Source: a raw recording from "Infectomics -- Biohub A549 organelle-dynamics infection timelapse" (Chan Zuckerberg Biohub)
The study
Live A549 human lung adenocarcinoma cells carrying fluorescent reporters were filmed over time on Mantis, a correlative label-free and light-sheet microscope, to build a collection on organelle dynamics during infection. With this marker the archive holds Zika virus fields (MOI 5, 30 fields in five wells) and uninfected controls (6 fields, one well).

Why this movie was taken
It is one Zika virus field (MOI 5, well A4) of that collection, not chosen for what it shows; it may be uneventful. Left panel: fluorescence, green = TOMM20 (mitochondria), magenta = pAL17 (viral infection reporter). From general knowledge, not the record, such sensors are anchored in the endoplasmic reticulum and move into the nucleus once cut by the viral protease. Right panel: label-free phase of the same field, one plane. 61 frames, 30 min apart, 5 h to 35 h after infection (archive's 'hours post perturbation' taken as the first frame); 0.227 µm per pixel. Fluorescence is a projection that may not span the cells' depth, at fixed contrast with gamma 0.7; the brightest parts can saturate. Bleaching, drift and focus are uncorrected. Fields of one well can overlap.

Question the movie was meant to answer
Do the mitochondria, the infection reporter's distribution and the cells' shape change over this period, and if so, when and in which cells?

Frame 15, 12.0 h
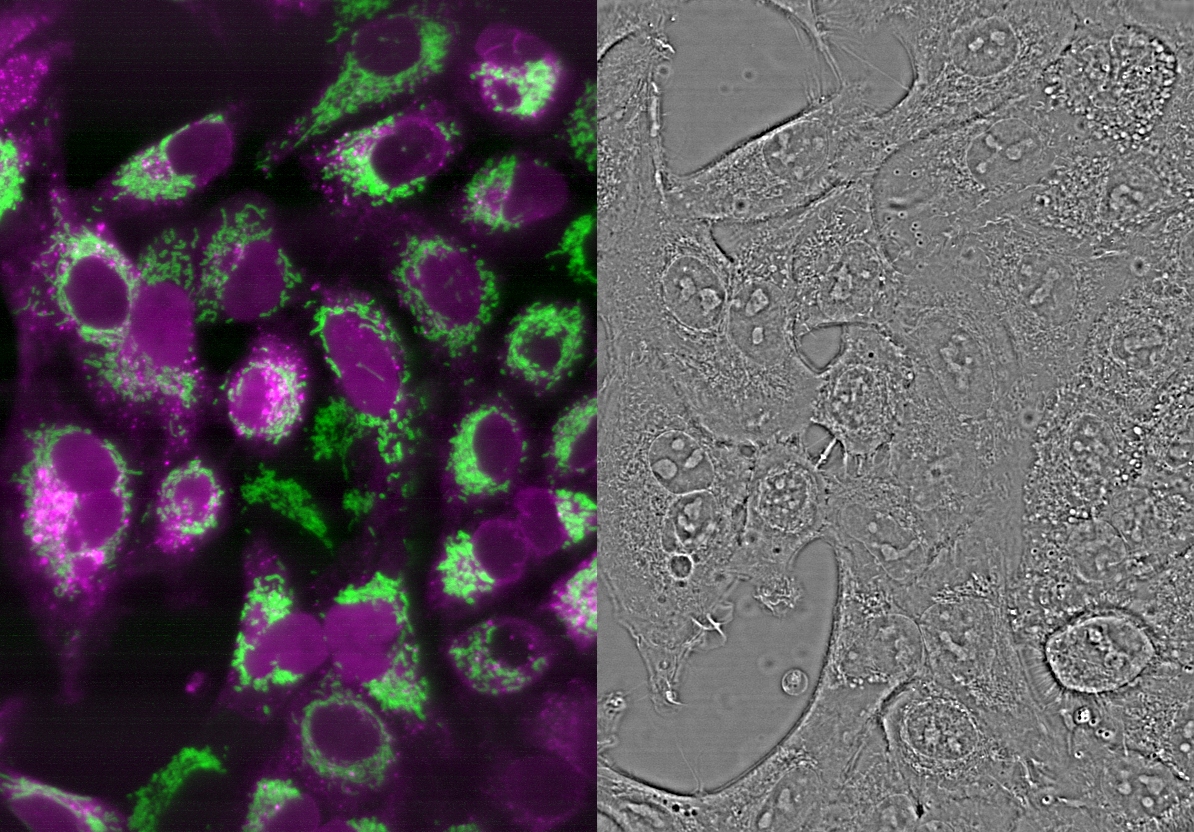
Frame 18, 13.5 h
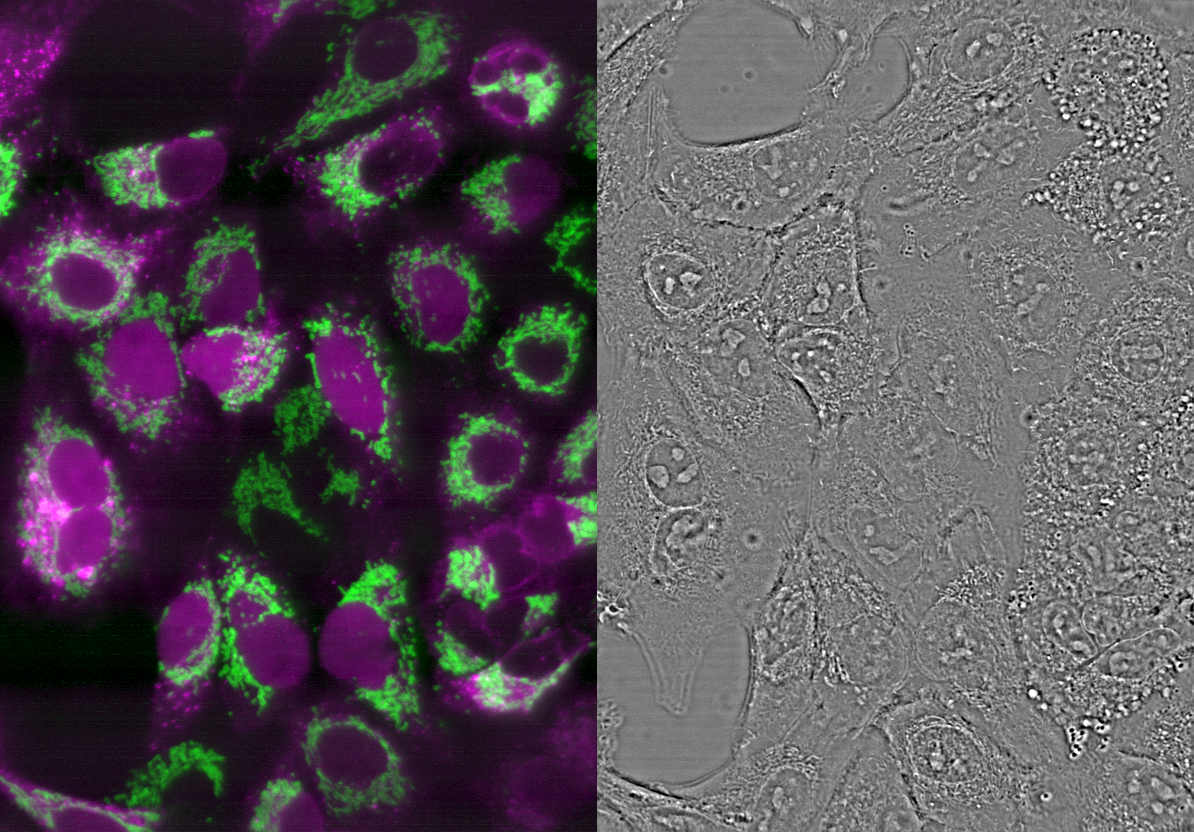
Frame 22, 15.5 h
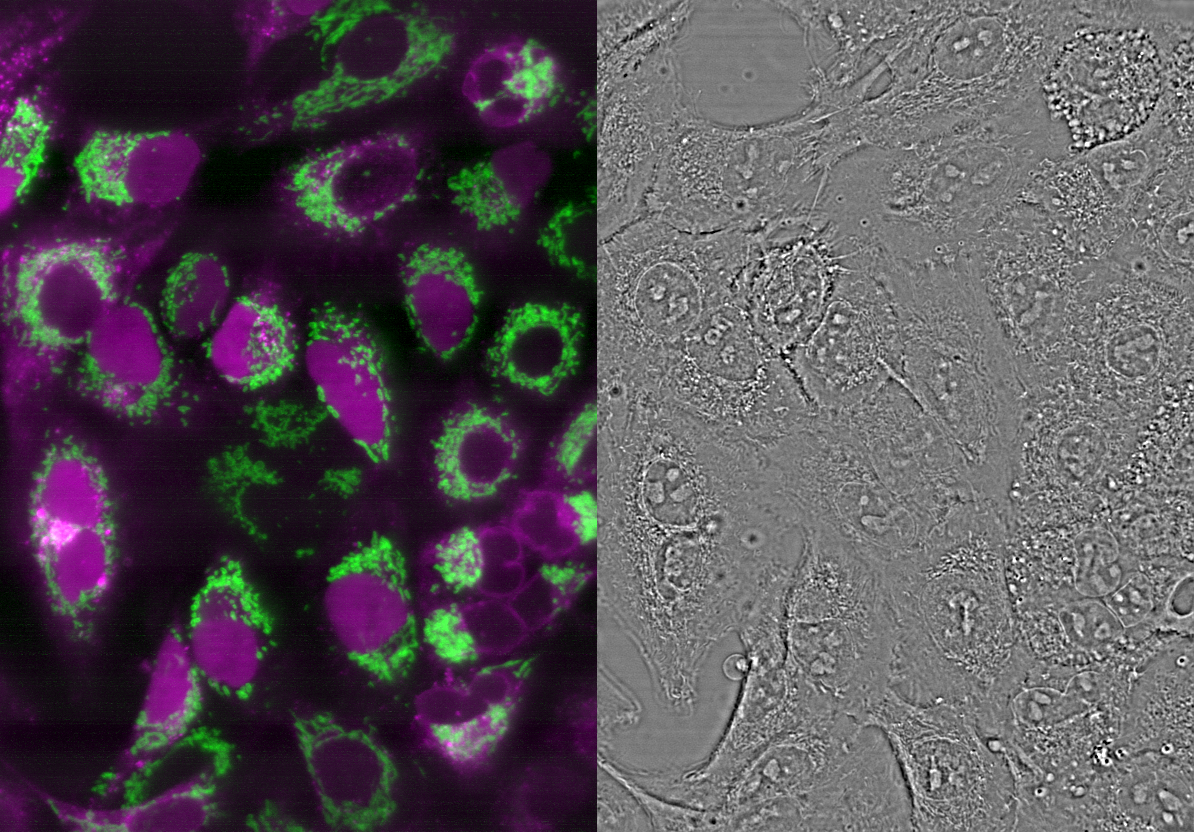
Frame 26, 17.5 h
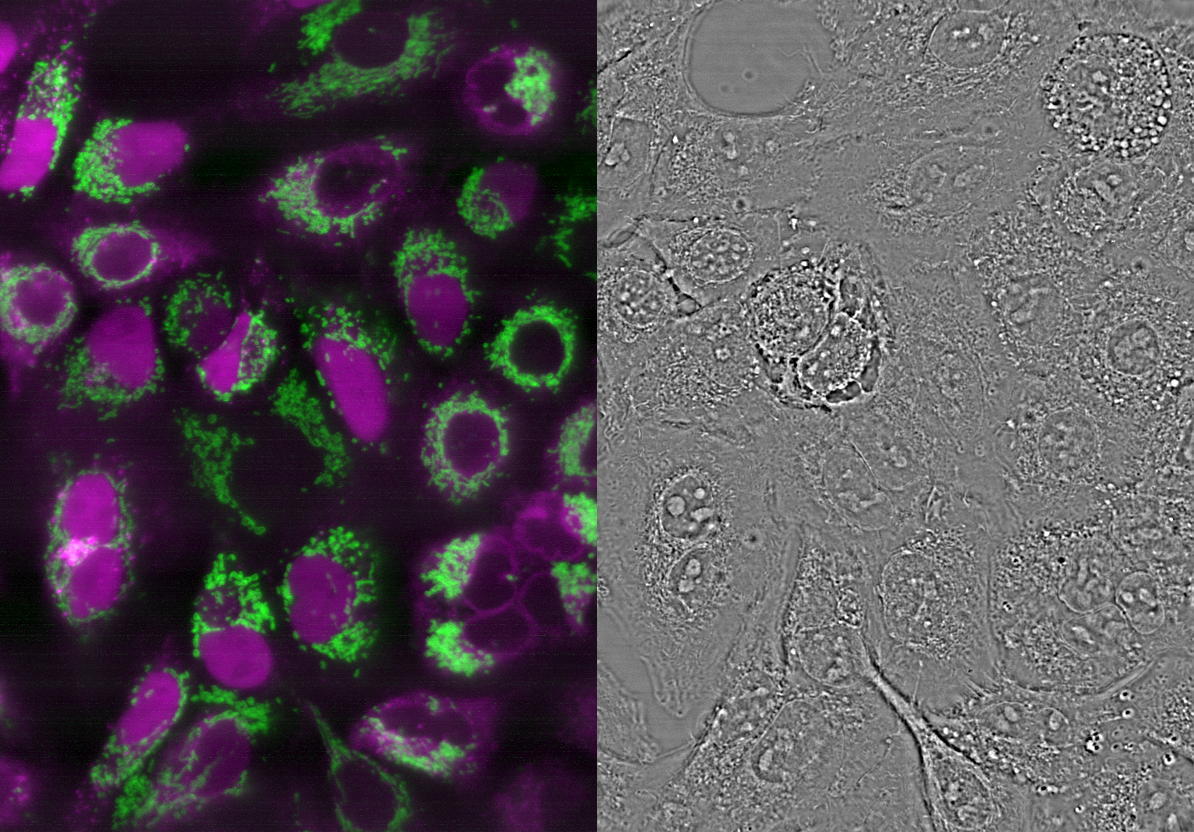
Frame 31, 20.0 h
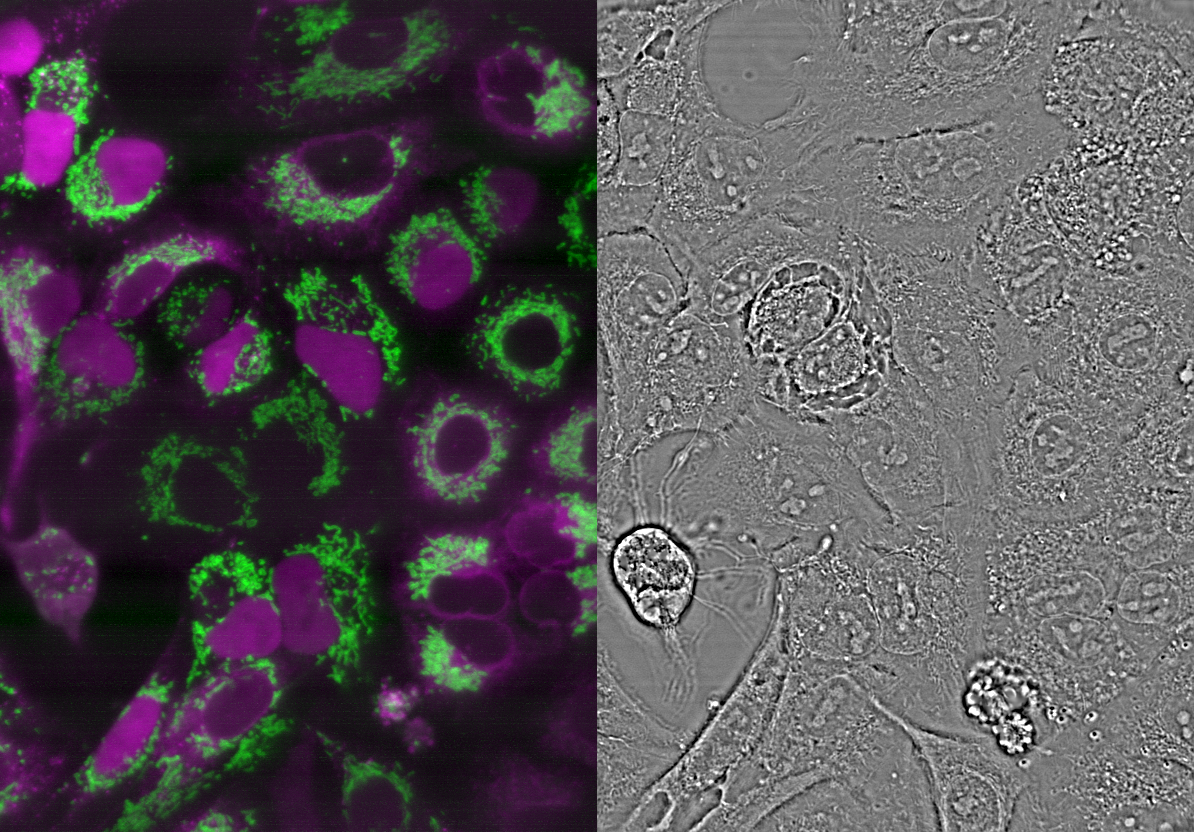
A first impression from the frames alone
Presumed sisters diverge: the lower converts at 29-32 h while the upper stays dark and divides. Seen: the pair appears after a rounding event near 12 h and keeps dark nuclei until about 29 h. The lower nucleus then fills without dividing. The upper stays dark, rounds at 33 h and divides. Inference: if they are sisters, virus established in the mother should have reached both, so the split favours infection after about 12 h (second round or slow entry) or strong sister-to-sister differences in replication or interferon state. The bridging cell's daughters (11.5 h) instead both filled soon after birth. This gives a natural test separating primary from later infection. Kinship is uncertain because an incoming neighbour confused the tracing.

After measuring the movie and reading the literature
The two diverging cells are not sisters
In a Zika-infected culture one of two touching lung cells shows the sign of infection from about 29 h while the other stays clear and divides, but tracing this one pair back shows that the cells come from two different mother cells that divided about three hours apart, so their split does not test whether infection passes through a division.

The question was whether two touching cells at the lower right of a Zika-infected field are sisters whose infection diverged after one division. For this one pair the reporter behaviour is real; the kinship is not.

The reporter is, from general knowledge, tethered to the endoplasmic reticulum until the viral protease cuts it loose, after which it collects in the nucleus. In the lower cell nuclear signal is flat at 19-26 until 28.5 h, then climbs to 54 at 34.5 h, while signal around its mitochondria falls from 45 to 24. That is redistribution within one cell, in a field whose magenta is fading, so display, focus and bleaching do not explain it. The upper cell's nucleus stays at 20-29 from 17.5 to 32.5 h; it rounds at 33 h and is two cells by 34.5 h.

Tracing backwards separates them. A stacked, mirror-image pair is already there at 5 h. Its upper member rounds at 9.0 h and is two cells by 9.5 h. Its lower member rounds only at 12.0 h. At 11.5 h both upper daughters and the undivided lower cell are in view together. The later upper cell is a daughter of the first division, the later lower cell of the second; they come to abut afterwards, recreating the look of a pair. At most they are cousins. The inference that virus in one mother should have reached both therefore has no basis. The lower cell's true sister leaves the frame as the lower cell begins to convert; the upper cell's true sister seems to stay dark, though its identity is less sure after about 27 h. A projection could not fake the two divisions, which show in the phase plane too.

What remains is that neighbours convert at very different times. Late filling also occurs in 2 of 3 other infected fields and was not seen at eight time points of one uninfected field. A threshold count was less clear: infected A3 fell like the control. The timing spread is known: with a similar reporter in A549 cells, translocation starts at 8-9.5 h and the converted fraction grows until about 28 h (PMC5850402). Whether a 29 h start is second-round or slow first infection is untested here.

I also looked for real sister pairs. Of six that could be scored, five agree and one splits (A3, born at 9.5 h: 23 to 70 in one daughter, 14-24 in the other). That pair differed in brightness from birth and one cell left early; uninfected pairs were not traced. It is a lead, not a result. I score the original finding low.

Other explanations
1. Sisters that diverged (first reader): excluded, since U1, U2 and undivided L0 are in view together at 11.5 h; about 0.03.
2. Second-round infection of L1 after about 12 h: possible. In published A549 work translocation begins 8-9.5 h after Zika infection, so a 29 h start leaves time for a second cycle (inference). Slow or low-dose first infection fits equally; this movie cannot separate them, about 0.5 each.
3. Interferon-protected U1: no readout, cannot tell.
4. Reporter change unrelated to infection: unlikely but not excluded by counting. Large filled nuclei above a fixed threshold (f1 to f61): uninfected 17 to 1; infected main 20 to 7, B2 12 to 6, B3 13 to 4, but A3 11 to 1, the same as the control. The better evidence is within the cell: cytoplasmic loss with nuclear gain.
5. Focus, drift or bleaching: wrong direction and seen in one cell only.
6. Projection: a z projection can lay cytoplasm over a nucleus or make cells seem to touch. It could not fake the two separate mitoses, which also show in the single-plane phase image, nor easily a steady 5 h rise in one nucleus. Light-sheet shading could change absolute brightness between neighbours.

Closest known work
PMC5850402 (opened), the nearest: A549 cells with an ER-anchored Zika protease reporter, live imaging at MOI 10. Same: translocation in individual cells from 8-9.5 h, with the converted fraction rising over the first 28 h and then a plateau (its Fig. 4f,g, per the text), so different start times among neighbours are already reported. Differs: no lineage or sister analysis in the passages read. Left as new here: nothing for this pair; for true sisters, a single A3 pair.
PMC9640912 (opened, passages): dengue reporter in U2OS, translocation from about 8 h; no lineage analysis in the passages read.
PMC11542551 (opened, passages): A549 clones keep high or low adenovirus susceptibility for at least 9 weeks. The nearest test of inherited susceptibility; different virus, clones and not filmed sisters.
PMC10627821 (abstract only): heterogeneity in early picornavirus replication shapes the antiviral response.
PMC4697819 (abstract only): phage P22, sister bacteria diverge by inheriting or not inheriting an episome; an analogy.

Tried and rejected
Automatic counting of filled nuclei by threshold: confounded by starting brightness, bleaching and seeding; it failed to separate infected A3 from the uninfected field. Reading the fate of L1's true sister: it leaves the frame at about 29-30 h. Lineage tracing across all 30 infected fields: not possible, only a few are available; B4 and three uninfected movies were not opened. Uninfected sister pairs were not traced.

